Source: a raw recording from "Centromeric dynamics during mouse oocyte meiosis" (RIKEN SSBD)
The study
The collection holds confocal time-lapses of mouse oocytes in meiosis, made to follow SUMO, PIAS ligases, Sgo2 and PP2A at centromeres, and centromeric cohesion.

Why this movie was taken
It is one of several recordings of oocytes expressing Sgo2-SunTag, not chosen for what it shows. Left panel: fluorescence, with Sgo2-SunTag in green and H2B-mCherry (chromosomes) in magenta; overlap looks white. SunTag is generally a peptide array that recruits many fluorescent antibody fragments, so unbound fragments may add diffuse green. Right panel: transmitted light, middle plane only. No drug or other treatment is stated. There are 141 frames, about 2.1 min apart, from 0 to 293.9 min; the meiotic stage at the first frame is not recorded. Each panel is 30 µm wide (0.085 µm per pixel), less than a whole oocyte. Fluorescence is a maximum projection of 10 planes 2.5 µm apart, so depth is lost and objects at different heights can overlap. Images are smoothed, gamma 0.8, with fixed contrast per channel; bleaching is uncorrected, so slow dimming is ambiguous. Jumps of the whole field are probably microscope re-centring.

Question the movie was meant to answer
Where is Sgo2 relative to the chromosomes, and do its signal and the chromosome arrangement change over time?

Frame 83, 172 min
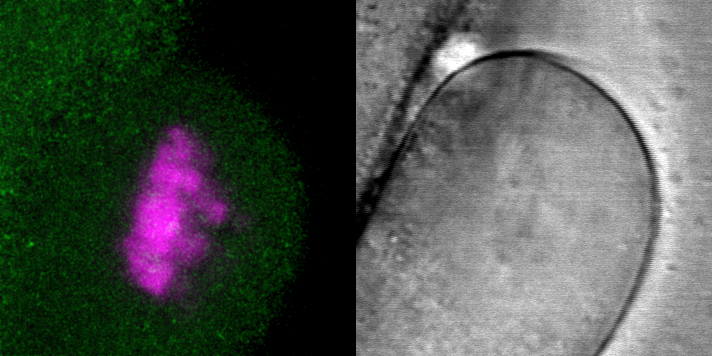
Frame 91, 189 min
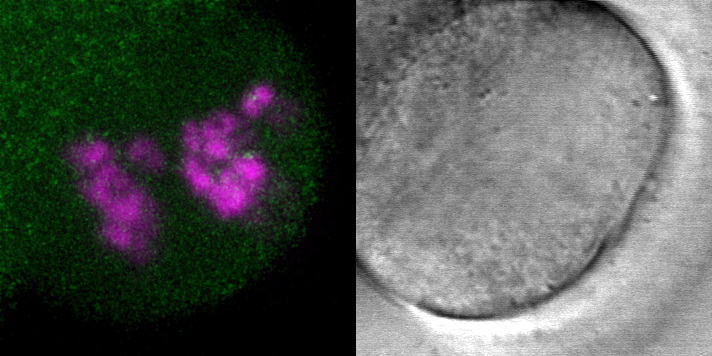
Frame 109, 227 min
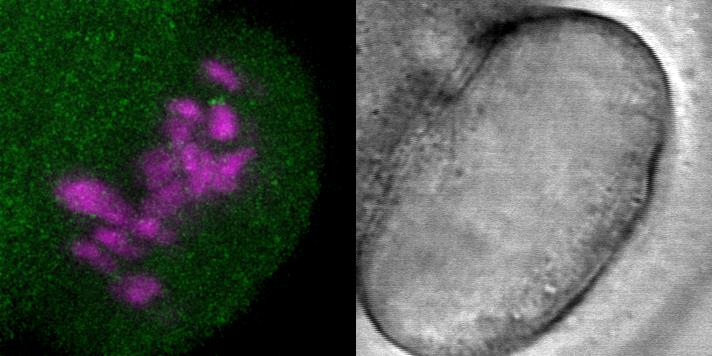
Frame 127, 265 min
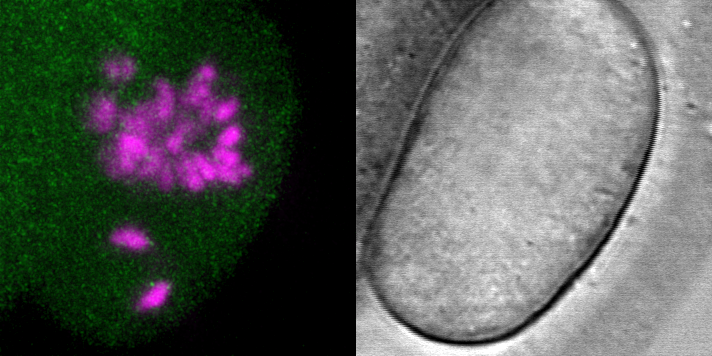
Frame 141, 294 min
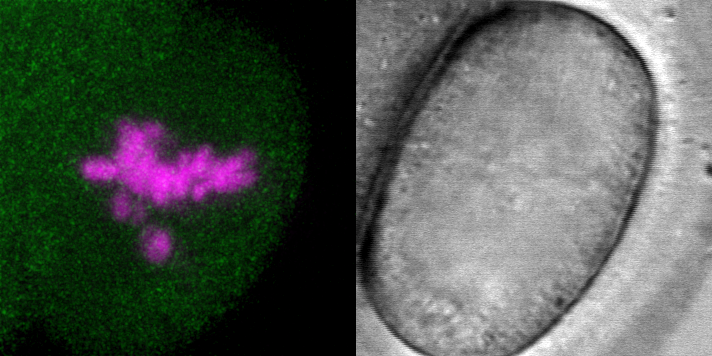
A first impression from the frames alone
Sgo2 spots reappear in the polar body as its compact chromosome mass breaks up. Seen: almost no spots from 99 to about 176 min, even on brighter chromosomes. Specks then appear around 189–193 min, with clear ones at 202, 210 and 218, and again at 244 and 269. They appear as one mass becomes two groups and then separate rods. Inference: the polar body probably enters a meiosis II-like state about 100 min after anaphase I, reloading Sgo2 as kinetochores become active. Sgo2 return and dispersal could share one trigger, such as rising CDK1 or BUB1 activity. Alternatively, separating the rods simply makes weak spots easier to see.

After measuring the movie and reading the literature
Cohesion protector briefly returns in discarded polar body
In the two polar bodies that could be followed, the discarded chromosomes lost the cohesion-protecting protein Sgo2 after the first egg division and weakly regained spots of it roughly 90-105 minutes later, around the time they loosened, as chromosomes kept in the egg also do.

No centromere, kinase or spindle marker is present, so what follows establishes that a signal returns, not why.

When the mouse oocyte divides, half of its chromosomes go into the first polar body. In this movie that set can be followed for over three hours. In meiosis I about 32 Sgo2 spots per frame sit on the chromosomes. They go within a few frames of anaphase I. In the sharp frames 48-56 almost none remain, though a small, threshold-sensitive excess at 57-66 warns that a little Sgo2 may persist.

Sgo2 then returns. From frame 83 the mass is slightly greener than its surroundings; discrete spots are clear from frames 91 to 104, 7.7 per frame against 1.9 for the same mask moved elsewhere, and this holds at four thresholds. The signal fades to background by frames 130-141. Similar fading in L13 and L17 means bleaching may contribute.

Could the spots merely have been hidden? Synthetic spots of similar brightness are recovered as well in the compact sharp mass as in the loosened one. Blurred ones are not, so frames 70-90 of this movie cannot prove absence or date the onset exactly. Maximum projection may lose spots between planes.

L18 supplies the second polar body and a cleaner onset: no excess in frames 45-75, about five extra spots in 79-90, starting while the mass is compact. So the return is seen in 2 of 2 polar bodies, about 90-105 minutes after anaphase. In 2 of 2 sets followed in the large cell, L13 and L17, it comes at about 75-83 minutes with more spots; in L13 loosening begins first. Return and loosening thus coincide within some ten minutes in all four movies, but their order varies, and a common trigger such as CDK1 or BUB1 is untested.

The best reading is that polar-body chromosomes enter a weak meiosis II-like state and re-recruit Sgo2. The nearest paper I opened, PMC12436617, states that Sgo2 leaves at meiosis I exit and is recruited again towards metaphase II in oocytes. What is left as new is only the polar-body case. PMC8629431, where meiosis II behaviour travels with the spindle and chromosomes, makes it unsurprising. The probable source, Ding et al. 2018, could not be read and may already plot this. Following both sets in one cell with a centromere marker would test whether the polar body is truly later and weaker.

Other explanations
1. Spots always present, hidden by compaction: about 12%. Against: eight synthetic spots of about the observed brightness put into the compact in-focus mass are mostly recovered (6.7 of 8 in L9 frames 48-66, 7.1 in 91-104; L18 3.2 in 45-75 and 2.6 in 81-90), so sensitivity did not improve at return. For: weak spots (amplitude 60) are found only 20-30% of the time, and the 57-66 excess suggests a little Sgo2 may persist.
2. Defocus: about 8% as sole cause. Synthetic blurred spots are almost never recovered (0.07-0.6 of 8), so L9 frames 70-90 cannot show absence. In-focus L9 frames 48-56 (excess 0.3) and L18 frames 67-75 still can.
3. H2B-mCherry bleed-through: about 1%; brightest chromatin has green ratio below 1.
4. Noise or cytoplasmic specks: under 5% for L9 91-104 and L18 79-90; not excluded for L9 85-90 and 130-141.
5. Aggregates in a dying polar body: about 10%; against, similar timing to the egg-side sets. End placement rests on one rod.
6. Fading by bleaching rather than release: open. L17 excess falls 24.6 to 15.6 and L13 13.4 to 4.5, so fading is not special to polar bodies.
7. Shared trigger against loosening exposing centromeres: unresolved.

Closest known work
Nearest, PMC12436617 (opened): endogenous Sgo2 is displaced from pericentromeric chromatin at meiosis I exit, then recruited again at high levels towards metaphase II. Same cycle, in the oocyte set. Left as new: a timed weak return in two polar bodies.
PMC8629431 (opened): meiosis II behaviour travels with the spindle-chromosome complex, not the cytoplasm; compatible, no polar-body Sgo2 in passages read.
PMC8013787 (opened): mNeonGreen-Sgol2 in mouse oocytes, meiosis II; no polar-body Sgo2 in passages returned.
PMC5612927 (opened): Mps1 and Bub1 in Sgo2 localisation; trigger candidates, untested here.
PMC7617652 (opened): human SGO2; no polar-body set in passages read.
Ding et al. 2018: not available.

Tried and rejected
First 5 SD counts against a ring were replaced by 6 SD with a shifted-mask null, then tested at 5-8 SD and fixed amplitudes. Automatic onset at L9 frame 59 was not taken as the return, since the count went back to null at 67-82, but the 57-66 excess is reported as contrary evidence. Green ratio was not used to time L13 and L17: it climbs from about 0.3-0.8 as the mass sits in a dark zone. Late polar-body counts in L18 (109-141) fall below the null (excess -1.0), which shows the null can overestimate when brighter cytoplasm is sampled. A check showed defocused spots are undetectable, so no absence is claimed for L9 frames 70-90. In L13 early frames part of the set lies outside the field. Brightness is not compared between movies. Searches for polar-body Sgo2 or kinetochore proteins found nothing on point.

Projection and processing: maximum projection of planes 2.5 µm apart can lose spots lying between planes or outside the stack and can place a speck from another height over a chromosome; the shifted-mask null covers random specks only. Gamma 0.8 and clipping affect brightness of MI spots, so I rely on counts. No averaging over frames creates the spots; they are visible in single frames.

